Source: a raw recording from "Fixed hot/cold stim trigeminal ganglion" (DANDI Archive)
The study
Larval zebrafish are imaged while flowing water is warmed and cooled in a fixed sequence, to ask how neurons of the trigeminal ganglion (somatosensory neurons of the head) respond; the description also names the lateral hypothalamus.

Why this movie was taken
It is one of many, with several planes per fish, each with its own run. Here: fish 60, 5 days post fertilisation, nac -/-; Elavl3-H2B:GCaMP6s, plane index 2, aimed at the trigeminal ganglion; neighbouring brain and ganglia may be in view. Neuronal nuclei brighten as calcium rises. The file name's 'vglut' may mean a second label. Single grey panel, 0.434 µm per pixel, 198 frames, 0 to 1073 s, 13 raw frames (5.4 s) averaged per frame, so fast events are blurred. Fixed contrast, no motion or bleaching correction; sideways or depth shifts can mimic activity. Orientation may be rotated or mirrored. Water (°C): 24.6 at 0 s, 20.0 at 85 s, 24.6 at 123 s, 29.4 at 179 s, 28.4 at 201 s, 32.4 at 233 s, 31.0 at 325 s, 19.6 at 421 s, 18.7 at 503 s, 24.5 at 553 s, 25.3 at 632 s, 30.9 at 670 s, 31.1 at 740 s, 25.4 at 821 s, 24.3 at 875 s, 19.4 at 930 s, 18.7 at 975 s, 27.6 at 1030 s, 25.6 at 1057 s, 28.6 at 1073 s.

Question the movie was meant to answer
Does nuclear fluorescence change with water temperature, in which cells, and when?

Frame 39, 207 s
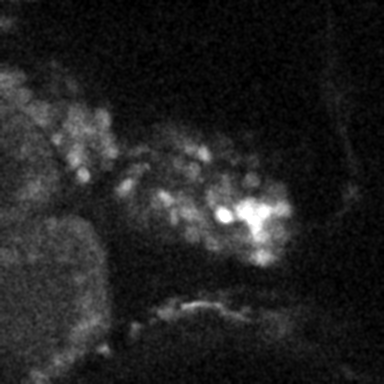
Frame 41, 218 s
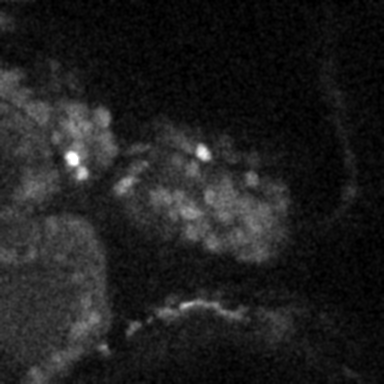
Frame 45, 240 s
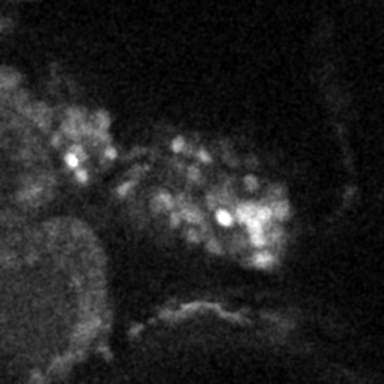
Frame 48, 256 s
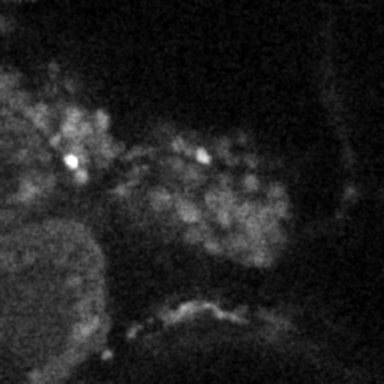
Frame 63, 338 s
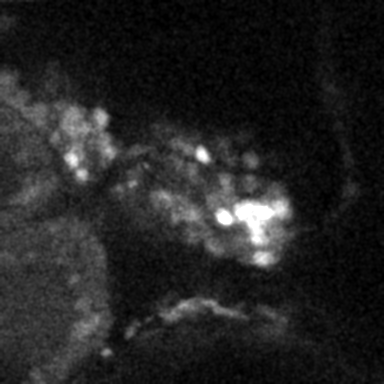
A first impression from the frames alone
A contiguous patch of trigeminal neurons fires as one unit in short all-together volleys, only in hot water in this run. Frames: neighbouring nuclei go from near baseline to saturation within one averaged frame at 207, 240, 338 and 670 s, and are mostly dim again one frame later, while outer-margin cells a few nuclei away do not follow. The volleys at 207 and 251 s came with no tissue shift. Established: trigeminal somata are not known for strong synaptic coupling to each other, and skin afferents can share a receptive field. Inference: the patch may be a somatotopic group driven by one touch or struggle event, a heat-sensitised polymodal population, or cells coupled electrically or through satellite glia. The unusual features are the joint recruitment, the spatial compactness and the absence of sustained firing during steady heat.

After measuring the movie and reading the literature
Head sensory neuron patch fires together, probably during movement
In three zebrafish larvae a small patch of face-sensing neurons in the same part of the ganglion lights up together for a few seconds, more often in warm water but also in cool water, and usually when the head shifts slightly, so a shared response to movement is the likeliest cause, though whether movement causes the firing was not tested.

What cannot be settled comes first: there is no behavioural film, no sub-second data and no paralysis control, so neither the cause nor the order of firing and movement is tested.

What is seen is solid. In fish 60, plane 2, seven nuclei in the outer half of the trigeminal ganglion brighten at least two- to fourfold together in 8 of 8 strict volleys and are mostly dim one 5.4 s frame later. They are far more compact than random ganglion nuclei (12.8 versus 32.9 µm). Averaging 13 raw frames could hide onset differences of up to about 5 s, so 'together' means within that window. A matching patch appears in plane 0 of the same fish and in both other fish, making 3 of 3 fish and 45 volleys, but every core nucleus joins in only 23 of the 45. Planes 3 and 4 of fish 60 lack it, from depth or from a quieter fish.

Hot-only does not generalise. Nine of 45 volleys fall below 26 °C, two of them at 20.6 °C during cooling. Rate still climbs steeply with temperature, from 0.11 to 1.34 per minute, across only three fish.

Movement is the strongest correlate found. On unregistered frames the brain lobe is displaced more than the local median in 38 of 45 volleys and the eye edge in 37 of 40, above temperature-matched frames in all four movies, while other bright transients carry little displacement. Yet only 27 of 116 large brain displacements hold a volley, and 7 of 45 volleys show no clear brain shift. Movement is therefore neither sufficient nor always visible. That warm larvae move more is established knowledge; that these cells report self-movement is inference.

Could depth shift fake it? Partly: some neighbours dim or brighten at volleys, and volleys fade faster than other transients. But no resting nucleus in the four fish-60 planes viewed is bright enough, and most displacements bring no volley. I leave about 8% for it, since plane 1 was not available.

Contact coupling is less likely, because 12 of 17 neighbours inside 20 µm correlate weakly and distant nuclei follow in 3 of 4 movies. Those followers join only about half the volleys, and fish 83 fails the test.

The nearest paper opened, PMC10423815, reports unexplained spontaneous trigeminal transients and no link of subtype to soma position. The recurring outer patch and its tie to displacement are what remain new, within an open-literature search that did not find the study's own paper. Raw 0.42 s frames, tail and jaw video, and paralysis would decide: volleys should vanish under paralysis if reafferent and persist if thermal, intrinsic or movement-triggering.

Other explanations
(1) Afferents trigger the movement (touch or nociception causing escape): same correlation, unresolved at 5.4 s; about 12%. (2) Direct heat drive: for, rate rises with temperature and all 8 main volleys are hot; against, 9 of 45 volleys are below 26 °C, including 20.6 °C during cooling in two movies; about 8%. (3) Electrical or satellite-glia coupling or intrinsic rhythm: against, 12 of 17 non-core nuclei within 20 µm correlate at 0.32 or less, and a nucleus 67-94 µm away follows (r = 0.63-0.79, shifted-null 95% limit 0.23-0.24) in 3 of 4 movies. But those followers join only about half the volleys (5 of 8, 7 and 6 of 17, 9 of 15), and fish 83 fails the test (best 0.50 against 0.51); about 7%. (4) Depth shift bringing bright nuclei into view: for, displacement at most volleys, one nucleus dimming, and in main more non-core nuclei crossing z = 3 up (7.3% vs 1.5%) and down (2.6% vs 0.8%) than in control frames, and unusually fast fading; against, peak core brightness of 0.5-0.6 is not found at rest (maximum 0.37) in the four fish-60 planes seen, most large displacements bring no volley, and the same nuclei decay over several frames in fish 83 and 47. Plane 1 was not available; about 8%. (5) External jolt or flow pulse: would move tissue and excite touch cells; volley times differ between runs, but not excluded; about 5%.

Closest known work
Nearest: PMC10423815 (opened, passages read), calcium imaging of larval zebrafish trigeminal and anterior lateral line neurons under touch. Same: strong spontaneous trigeminal calcium transients in many recordings, source and function stated as unclear; two mechanosensory subtypes. Differs: it found no connection between subtype and anatomical location; no compact synchronous group, temperature series or movement link in the passages read. Left as new: the compact outer-ganglion group, its recurrence in 3 fish and its association with tissue displacement. PMC5499942 (opened, passages): silencing isl2b mechanosensory neurons, trigeminal included, slows swimming; recording Rohon-Beard cells during contraction is listed as a future experiment. PMC4179717 (opened, passages): corollary discharge gates spinal touch interneurons during self-generated movement; not ganglion cells. Haesemeyer et al. 2018 on heat-evoked swimming is cited in PMC10423815; a guessed id was not in the open collection, so not read.

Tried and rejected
First movement tests used frames registered with the bright patch included and were mixed: fish 83 brain p = 0.06, plane 0 brain p = 0.08, fish 47 p = 0.505 in the first version; image decorrelation was significant in some regions only, and sharpness showed nothing consistent in either direction. They are superseded by a check on unregistered frames. First compactness test included eye-edge nuclei; redone in a check. A 229 s event came from baseline overlap between close volleys and was dropped. A 10-11 nucleus event at 261-272 s in plane 4 coincides with a brain-wide brightening and is not counted. Plane 3's largest event (6 nuclei, 784 s) is scattered, not a patch. Onset order cannot be measured at 5.4 s. Averaging 13 raw frames could make cells firing up to 5 s apart look simultaneous, so 'all together' means within about 5 s.

